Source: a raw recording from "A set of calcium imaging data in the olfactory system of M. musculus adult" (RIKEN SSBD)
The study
In vivo two-photon GCaMP imaging of the adult mouse olfactory system (sensory neuron cell bodies, their axon terminals in glomeruli, mitral/tufted dendrites and cell bodies), comparing activity during nasal airflow and during odors at several dilutions.

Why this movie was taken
It is one of many trials, not chosen for what it shows, and may be uneventful. A living, tracheotomized mouse, GCaMP3 (brighter when calcium rises) in mitral/tufted cells; dendrites in glomeruli are inferred. Odor valeraldehyde 1:100 (inferred from the file label) for 12 s; onset at about 55 s is inferred, not recorded, so the end would be about 67 s. Artificial sniffing, one cycle per 0.6 s (inferred), about 6 frames. Both panels show the same 342 x 24 µm strip, 0.66 µm per pixel. Top: fluorescence, lightly smoothed. Bottom: dF/F against the 48-53 s mean, 4 µm blur: black no change, red +30%, yellow +80%, white +150% or more, blue -25%, cyan -50%. Frames 0.100 s apart, each the mean of 3 scans, 48.0 to 75.9 s of an 81 s recording. No motion or bleaching correction, so tissue shifts can mimic signal changes; detector offset not subtracted.

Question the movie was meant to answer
Does calcium in this strip change around the odor period or with the sniff cycle, and if so where, when and in which direction?

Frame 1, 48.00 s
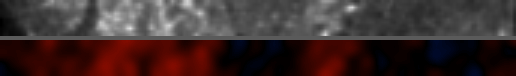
The strip crosses tissue in the mouse olfactory bulb where mitral and tufted cells carry GCaMP3, so brightness reports both calcium and how much labelled membrane is present. In each glomerulus, axons of sensory neurons sharing one odorant receptor release glutamate onto the apical dendritic tufts of these output cells. Depolarization opens calcium channels and NMDA receptors, while periglomerular and granule cell inhibition limits or suppresses the response. Airflow alone can drive this circuit, since many sensory neurons also respond to mechanical pressure and bulb activity often follows the sniff. The experiment asks what valeraldehyde adds to that rhythm.

Before the inferred odor onset, the tissue is in its airflow-only state. The brightest, tangled neuropil spans about 90 µm, the scale of one glomerulus or two adjoining ones, and is probably dendritic tuft; a dark gap separates it from a dimmer patch at the tissue edge. Calcium signal there, and in a smaller patch with a few bright spots, sits modestly above its own 48–53 s mean, by perhaps 10–20%, while the dim neuropil between and beyond stays near baseline. This patchiness fits glomerulus-specific activity, possibly one phase of the sniff cycle, but a single frame cannot exclude spontaneous firing, slow drift or tissue movement.

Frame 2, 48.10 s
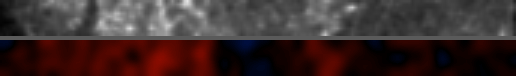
The pattern of resting activity holds over this tenth of a second: calcium in the bright tuft-like neuropil and in the smaller spotted patch stays modestly above its mean, while the dim neuropil between them remains at or slightly below it. That the same patches are raised in two successive frames makes pure detector noise a less likely explanation for them, though slow drift or a small focus shift could still produce it.

Within the bright neuropil, the part beside the dark gap falls back by several percent while the opposite side keeps its signal. If real, this could mean that two tufts, or two neighbouring glomeruli, are relaxing at different times as calcium is pumped out and GCaMP3 releases it. The drop is small enough to be frame-to-frame flicker, however, and 0.1 s covers only about a sixth of a sniff cycle, so it shows no rhythm yet.

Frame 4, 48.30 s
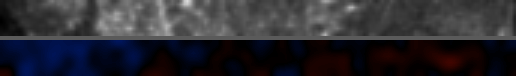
Calcium in the bright tuft-like neuropil and the tissue-edge patch is probably relaxing together between bouts of airflow-driven excitation. Over 0.2 s the edge patch falls from about 7% above its mean to 6% below, and the bright neuropil from about 11% above to 2% below. Neither clearly leads, so the earlier dip beside the dark gap now looks more like the start of a shared decline than flicker. Dipping below a mean taken over several sniffs may simply be the trough of a cycle, and need not mean inhibition.

The smaller spotted patch also loses most of its elevation, while the dim neuropil beyond it rises slightly, close to noise, so any opposite phase there is a guess.

The drop is fast for GCaMP3, whose transients usually decay over several tenths of a second, and it also spans the dim gap, so out-of-focus glow contributes. The tissue landmarks hold their lateral positions, but a breathing-linked focus shift remains possible. A repeat about 0.6 s later would favour sniff locking, though airflow-linked movement could repeat too.

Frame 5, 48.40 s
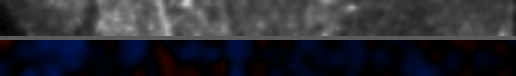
The output-cell dendrites across most of the strip are now at or slightly below their mean calcium, as expected if they are in a lull between excitatory bouts. The tissue-edge patch is still low, but its outer part has begun to return toward the mean, so its decline has probably stopped. The spotted patch and the dim neuropil beyond it slip from slightly above the mean to slightly below. That weakens the earlier guess of an opposite phase there: these regions may simply lag, or their few-percent changes may be noise.

One exception lies in the bright neuropil, where a thin process, probably a dendrite, looks sharper and sits modestly above its mean, with lower signal beside it. Local calcium entry could do this, but a small shift or focus change across a bright, narrow structure would give the same paired gain and loss. A shared trough is plausible, but no cycle has yet repeated.

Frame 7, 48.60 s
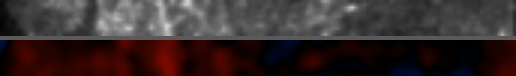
The output cells have probably begun a new bout of airflow-driven excitation, well before the inferred odor onset. Calcium in the edge patch and bright tuft-like neuropil swings within 0.1 s from at or below the mean to slightly above it, then climbs further, to roughly 5–15% above. Glutamate from sensory axons could drive such a shared rise by depolarizing both sets of dendrites.

The thin process that stayed raised during the lull is now the strongest site, along with its surroundings. Its earlier rise may therefore have been the start of calcium entry here, which weakens the explanation of a purely local shift. The spotted patch recovers only partly, and the dim neuropil beyond stays mixed, near noise, except for a small rise at its far end.

The raised state returns about 0.6 s after the first frame, as sniff locking predicts, but this is only one repeat. The dim gap brightens too, so out-of-focus glow or airflow-linked movement may contribute.

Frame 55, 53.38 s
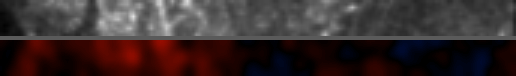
The output cells are still in the airflow-only state, and their calcium has kept rising and falling once every 0.60 s, as sniff-driven excitation should. In the bright neuropil a slower swing carries the rhythm: whole cycles sank several percent below its mean around 49.5-50.5 s and have since climbed, so the peak at 52.8 s, about 20% above the mean overall, is the largest so far, while many earlier peaks stayed below 10%. Calcium then falls close to the mean within 0.3-0.4 s and is climbing again to about 10%.

The edge patch swings in step with it, without a measurable lag, reaching about 11% and falling to 4% below its mean. The dim gap between them follows at nearly the same relative strength, so out-of-focus glow must be shared across this region and the two tufts' airflow rhythms cannot be fully separated.

The spotted patch carries only about half that rhythm, apart from one isolated rise to about 12% near 51.6 s, and the dim neuropil has almost none. That selectivity argues against a field-wide brightness change, and lateral movement is far too small to explain it, although focus shifts linked to airflow remain possible. The thin process highlighted earlier is not a consistent leading site. This rhythm is the baseline any odor response must exceed.

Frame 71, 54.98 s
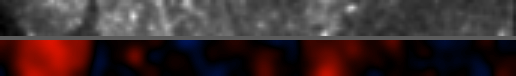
The output cells in two separate places are probably receiving their first odor-driven input: calcium there jumps just as the next sniff is due, by more than airflow alone has produced. In the preceding cycle, most of the strip dips below its mean, the edge patch reaches only about 8% above it and relaxes over 0.2-0.3 s. Within the next 0.1 s, edge-patch calcium climbs from its mean to about 20% above, with parts near 28%. The spotted patch reaches about 10%, and about 20% where it is strongest. The bright neuropil, which follows the airflow rhythm more strongly, stays near its mean except for one spot already raised throughout the cycle.

The edge patch normally rises together with the bright neuropil, so its early, solitary rise suggests a different source of drive. Glomeruli whose receptors bind valeraldehyde, passing glutamate to their own tufts, would do this. The dim gap hardly brightens, which argues against a general focus or brightness change. Still, this is one frame at an only inferred onset, so an unusually strong airflow bout or local movement remains possible.

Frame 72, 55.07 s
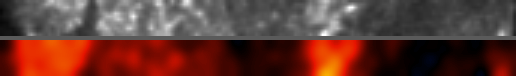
The output cells in the edge and spotted patches are now in a strong, still-growing excitation that exceeds every airflow bout seen so far. In 0.1 s, calcium climbs from about 20% to nearly 40% above the mean across the edge patch. The spotted patch reaches about 35% overall and overtakes it at its brightest processes, at about 60%. GCaMP3 reports calcium with a lag, so such a steep rise suggests a brief, synchronized volley of sensory glutamate, probably with burst firing and NMDA-receptor current adding calcium entry. The spotted patch followed airflow only weakly, so its large response is the better evidence for an odor-tuned glomerulus.

The bright neuropil joins about 0.1 s later at only 10-25%, within its airflow range, so it may simply be following the sniff. The far end also rises slightly, while the dim neuropil before it stays near baseline. The bright processes brighten in place, making tissue shift a poor explanation, though the odor's arrival remains inferred.

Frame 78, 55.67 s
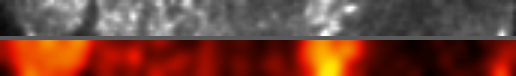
The output cells in the edge and spotted patches now carry the sniff rhythm on top of a sustained excitation. The edge patch peaks near 50% above its mean, falls to just under 30% over 0.3 s, then climbs back to nearly 50%. The spotted patch reaches about 85% at its brightest, eases to roughly 60% and returns to about 80%. Each inhalation probably delivers a fresh volley of sensory glutamate before calcium from the last has cleared; slow GCaMP3 release and continued firing between sniffs could both hold the troughs up.

The bright neuropil peaks just under 30%, slightly above its largest airflow peak, then sinks to about 10% and begins rising a frame after the edge patch. It may therefore receive some odor drive, contrary to my reading of it as within its airflow range. The two tufts rose together under airflow alone, so this lag appears with the odor and suggests that odor input reaches the edge patch earlier in the sniff. The small far-end spot cycles too, near 30%. The dim neuropil beside it rises only about 5%, without a clear rhythm, and that between the bright neuropil and the spotted patch by 10-13%, so the response remains selective, with some glow or weak drive around it.

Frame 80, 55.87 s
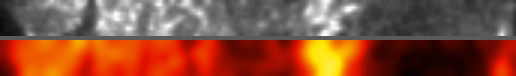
The output cells of the bright neuropil are now being recruited more strongly than by any earlier sniff, while the edge patch has already reached its peak. Calcium across the bright neuropil rises from about 18% to 31% above its mean in 0.1 s, then reaches roughly 36%, and about 45% beside the dark gap. This exceeds its airflow peaks and its first odor-period peak, strengthening the case for a weaker or later odor drive here. The edge patch holds near 50%, so the lag between tufts recurs.

The spotted patch climbs from about 55% to nearly 70% overall, and close to 100% where it is brightest, then levels off. Calcium left from the last volley probably adds to the new one. The edge patch, by contrast, barely exceeds its previous peak, perhaps because periglomerular inhibition or receptor adaptation caps it.

The far-end spot holds near 35%, and the neighbouring dim neuropil rises only about 5%, which argues against a large field-wide change. The dim neuropil between the bright tufts and the spotted patch climbs to about 18%, and the dim gap brightens too; both probably collect glow from the flanking tufts, though weak local drive is possible.

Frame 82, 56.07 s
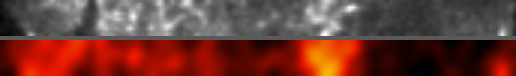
The output cells across all the responding patches are now relaxing between odor-period sniffs, probably because sensory glutamate release has paused and calcium is being cleared from their dendrites. The edge patch drops from about 49% above its mean to 40%, then 28%. The spotted patch falls from about 95% at its brightest to 80%, then just over 60%. The bright neuropil eases from 36% to 31% before dropping to 20%, so it declines a little later than the edge patch.

Each patch stops at about the level of its previous trough or above it: the edge patch returns to just under 30%, the spotted patch to about 60%, and the bright neuropil stays above its last trough of about 10%. The sustained excitation beneath the sniff rhythm has therefore held through a second odor sniff, with no sign yet of adaptation. The far-end spot relaxes too, from about 36% to 26%.

The steep last step is fast for GCaMP3, and the dim gap falls with the tufts beside it, so shared glow is included and an airflow-linked focus shift may exaggerate the drop. Even so, the spotted patch keeps a strong response at the trough.

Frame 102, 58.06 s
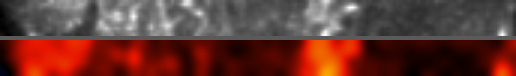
The odor response has passed its maximum, and what fades first is the excitation left between inhalations. One sniff after the last trough, at about 56.4 s, the output cells reach their strongest calcium: about 50% above the mean in the edge patch, 70% across the spotted patch with parts near 100%, and 44% in the far-end spot. By now the edge patch peaks at about 40-43% and sinks to about 17% before rebounding past 30%. The spotted patch peaks near 60%, about 85% at its brightest, with troughs near 32%. The sniff-paced swing is as large as before in the edge patch, so each inhalation still delivers its volley while the sustained part declines, perhaps through inhibition.

The bright neuropil falls from peaks of about 36% to 20-24%, close to its largest airflow peak. Its average over a cycle stays near 15%, above any cycle before the odor, so its odor-period gain is weaker than at first but has not gone. One spot in it stays higher. The far-end spot peaks again near 44%, which argues against uniform bleaching or dimming. The edge patch still rises and falls about 0.05 s ahead of the bright neuropil, half a frame and so easy to miss, as expected if odor input reaches the two at different times in the sniff.

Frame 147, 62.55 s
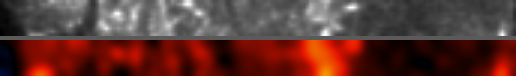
The output cells of the edge and spotted patches are adapting to the continued odor at a similar rate, while still answering each inhalation. Averaged over a sniff, edge-patch calcium has fallen from about 28% above its mean to about 20% since the last note, and the spotted patch from about 43% to 30%, a loss of roughly three-tenths in both. The edge patch now swings between about 10% and 30%. The spotted patch swings between about 25% and 43% overall, or 40% and 60-65% at its brightest. Both rise within about 0.2-0.3 s and return to their starting level after 0.6 s.

The edge patch's swing has hardly shrunk, so its loss is mainly in the sustained signal. Fatigue of the sensory neurons should weaken each volley as well, which makes inhibition, or less firing between inhalations, the better guess there. One spot at the edge patch's margin stays brighter, falling only to about 30% when the rest is near 10%, but it cycles with the sniff, so it probably shares the drive rather than firing independently; it could also belong to a neighbouring glomerulus.

The bright neuropil still peaks at about 22% and falls to 8-10%. The far-end spot has lost little, at 25-35%, which argues against uniform bleaching as the cause of the decline.

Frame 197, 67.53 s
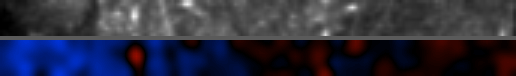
The odor-driven excitation is probably ending: within one sniff cycle, the output-cell dendrites lose both the odor-period pulses and the sustained signal that had bridged the troughs. Up to the sniff that peaks at 66.6 s, the edge patch still pulses to about 27% above its mean and the spotted patch to nearly 40%. The next inhalation raises the edge patch not at all. The spotted patch only hovers near 22%, about 35-45% at its brightest, then falls over 0.4 s to a few percent. The far-end spot drops similarly, from about 26% to 7%. Loss of sensory glutamate followed by calcium clearance and GCaMP3 release would explain this, and the timing fits the inferred odor offset.

The edge patch passes straight through its mean to about 15% below. Its margin spot falls too, from about 15% above to 13% below, so the sustained signal there probably depended on odor. Lingering inhibition or sensory fatigue could suppress its resting activity.

The bright neuropil still gives its usual small airflow peak at this missed pulse, which suggests that the sniff itself continued and only the odor drive stopped. It then dips slightly below its mean, except for one spot that stays raised as its surroundings dim. That contrast and the darkening gap could reflect a focus shift, but the near-baseline dim neuropil argues against uniform bleaching.

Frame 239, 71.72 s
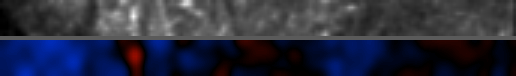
The output cells have lost the odor-driven excitation and returned to a weak sniff rhythm, about 4-5 s after the inferred offset, and the edge patch now rests below its pre-odor level. Its calcium reached about 20% below the mean just after 68 s and still cycles there, here from about 19% below to 6% below. The swing is about a third smaller than before the odor, so both its resting calcium and its response to airflow are reduced. The spotted patch, once the strongest responder, shows no such lasting deficit: it has varied from about 8% below to 8% above its mean since offset, within its pre-odor range. The far-end spot is near baseline.

Lingering granule or periglomerular inhibition, an afterhyperpolarization, or fatigued sensory neurons could cause the edge patch's undershoot. Dim neuropil near its mean argues against uniform bleaching, but local focus drift remains possible.

The bright neuropil resembles its airflow-only state, with slightly smaller swings: it rises over about 0.3 s from roughly 7% below its mean to 6% above, then falls again. Its persistent spot stays about 15-25% raised and strengthens with that peak, so it probably carries some sniff-driven calcium; the steady elevation could still be drift.

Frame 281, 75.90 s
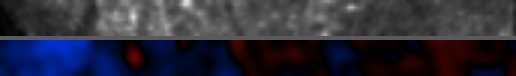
The output cells are back under airflow drive, about 8-9 s after the inferred odor offset, and the edge patch's suppression is lifting slowly. Its calcium climbs from about 12% below its mean to 2% below in 0.3 s, then sinks to about 15% below by 0.6 s. Peaks and troughs both sit about 4-5% higher than in the last note, so the whole resting level is recovering rather than the peaks alone. Its sniff swing is still smaller than before the odor, which fits residual inhibition, an afterhyperpolarization or reduced sensory drive, though focus drift could also lower the level.

The spotted patch stays within a few percent of its mean overall, and its brighter side rises briefly with the sniff. The bright neuropil swings from about 7% below to 6% above and has returned to the edge patch's timing: with the odor gone, the two rise and fall together again, so the lead of the edge patch belonged to the odor period. The persistent spot stays only about 15-20% raised, less than before, where slow drift is as plausible as sustained calcium. Small rises in the dim neuropil stay close to noise.

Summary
In each glomerulus, sensory axons excite mitral/tufted dendrites with glutamate, while local inhibition shapes the calcium response. From 48 to 55 s, airflow alone drove weak cycles 0.60 s apart, in step in the bright tuft-like neuropil (usually below 10% above its mean, at most about 20%) and the tissue-edge patch. At 54.98 s, calcium jumped in the edge and spotted patches, and by 56.4 s it reached about 50% and 70% (near 100% at its brightest). Sniff-paced swings rode on sustained excitation, as expected if each inhalation adds sensory drive before calcium clears. The bright neuropil peaked at 36%, then stayed modestly raised; a far-end spot held near 30%. Over the odor period the sustained part roughly halved in both the edge and spotted patches, while the edge patch's sniff swing was almost unchanged. The inhalation due near 67 s gave the edge patch no pulse, and the excitation collapsed by 67.5 s. The edge patch then cycled below baseline, about 20% low at 68 s and 2-15% low at the end, whereas the spotted patch returned to its pre-odor range.

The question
Yes: calcium rises in selected patches during the odor period and follows the sniff. The kymograph through the spotted patch shows a steep rise near 55.0 s, bands 0.6 s apart and a fall near 67.5 s, matching the inferred 12 s odor. The frames at 55.67 and 58.06 s show large increases in the edge patch, spotted patch and far-end spot. Dim neuropil between the bright tufts and the spotted patch rises by 10-18%, partly perhaps as glow, and that beyond by only about 5%. The edge patch later falls below baseline (67.53-75.90 s). Both the odor-period increase and the 0.60 s rhythm, present before, during and after, are clear, and three repeat trials of this strip show the same pattern. Lateral movement linked to the sniff is below 0.1 µm. The answer is partial on cause, because odor and sniff times are not recorded and focus shifts cannot be excluded.

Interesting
Odor changes when the edge patch fires within the sniff. Under airflow it cycles together with the bright neuropil; during odor it runs about 0.04-0.05 s ahead, then rejoins it afterwards, and the repeats agree. Its sensory neurons may answer valeraldehyde earlier in the sniff than they answer pressure. I am fairly confident of the shift, less of its cause. Vary odor dilution and airflow separately while recording airway pressure.

Sustained excitation fades more than the inhalation-driven swing. In other work, 30 s of odor weakened later glomerular responses mainly through adaptation of the sensory neurons [PMC4585128]; here the edge patch's nearly constant swing suggests that inhibition or less firing between sniffs also matters. The far-end spot loses only about a tenth. Image sensory terminals and output dendrites together, then block GABA-B receptors.

The edge patch stays below baseline for at least 8 s after offset, with a smaller airflow swing. The repeats show it too, which makes chance focus drift unlikely, but bleaching or a repeatable movement could contribute. Lingering inhibition, afterhyperpolarization or reduced sensory drive could cause it; confidence is moderate. Repeat with a calcium-insensitive marker, no-odor trials and longer recordings, then use local GABA-receptor blockers.

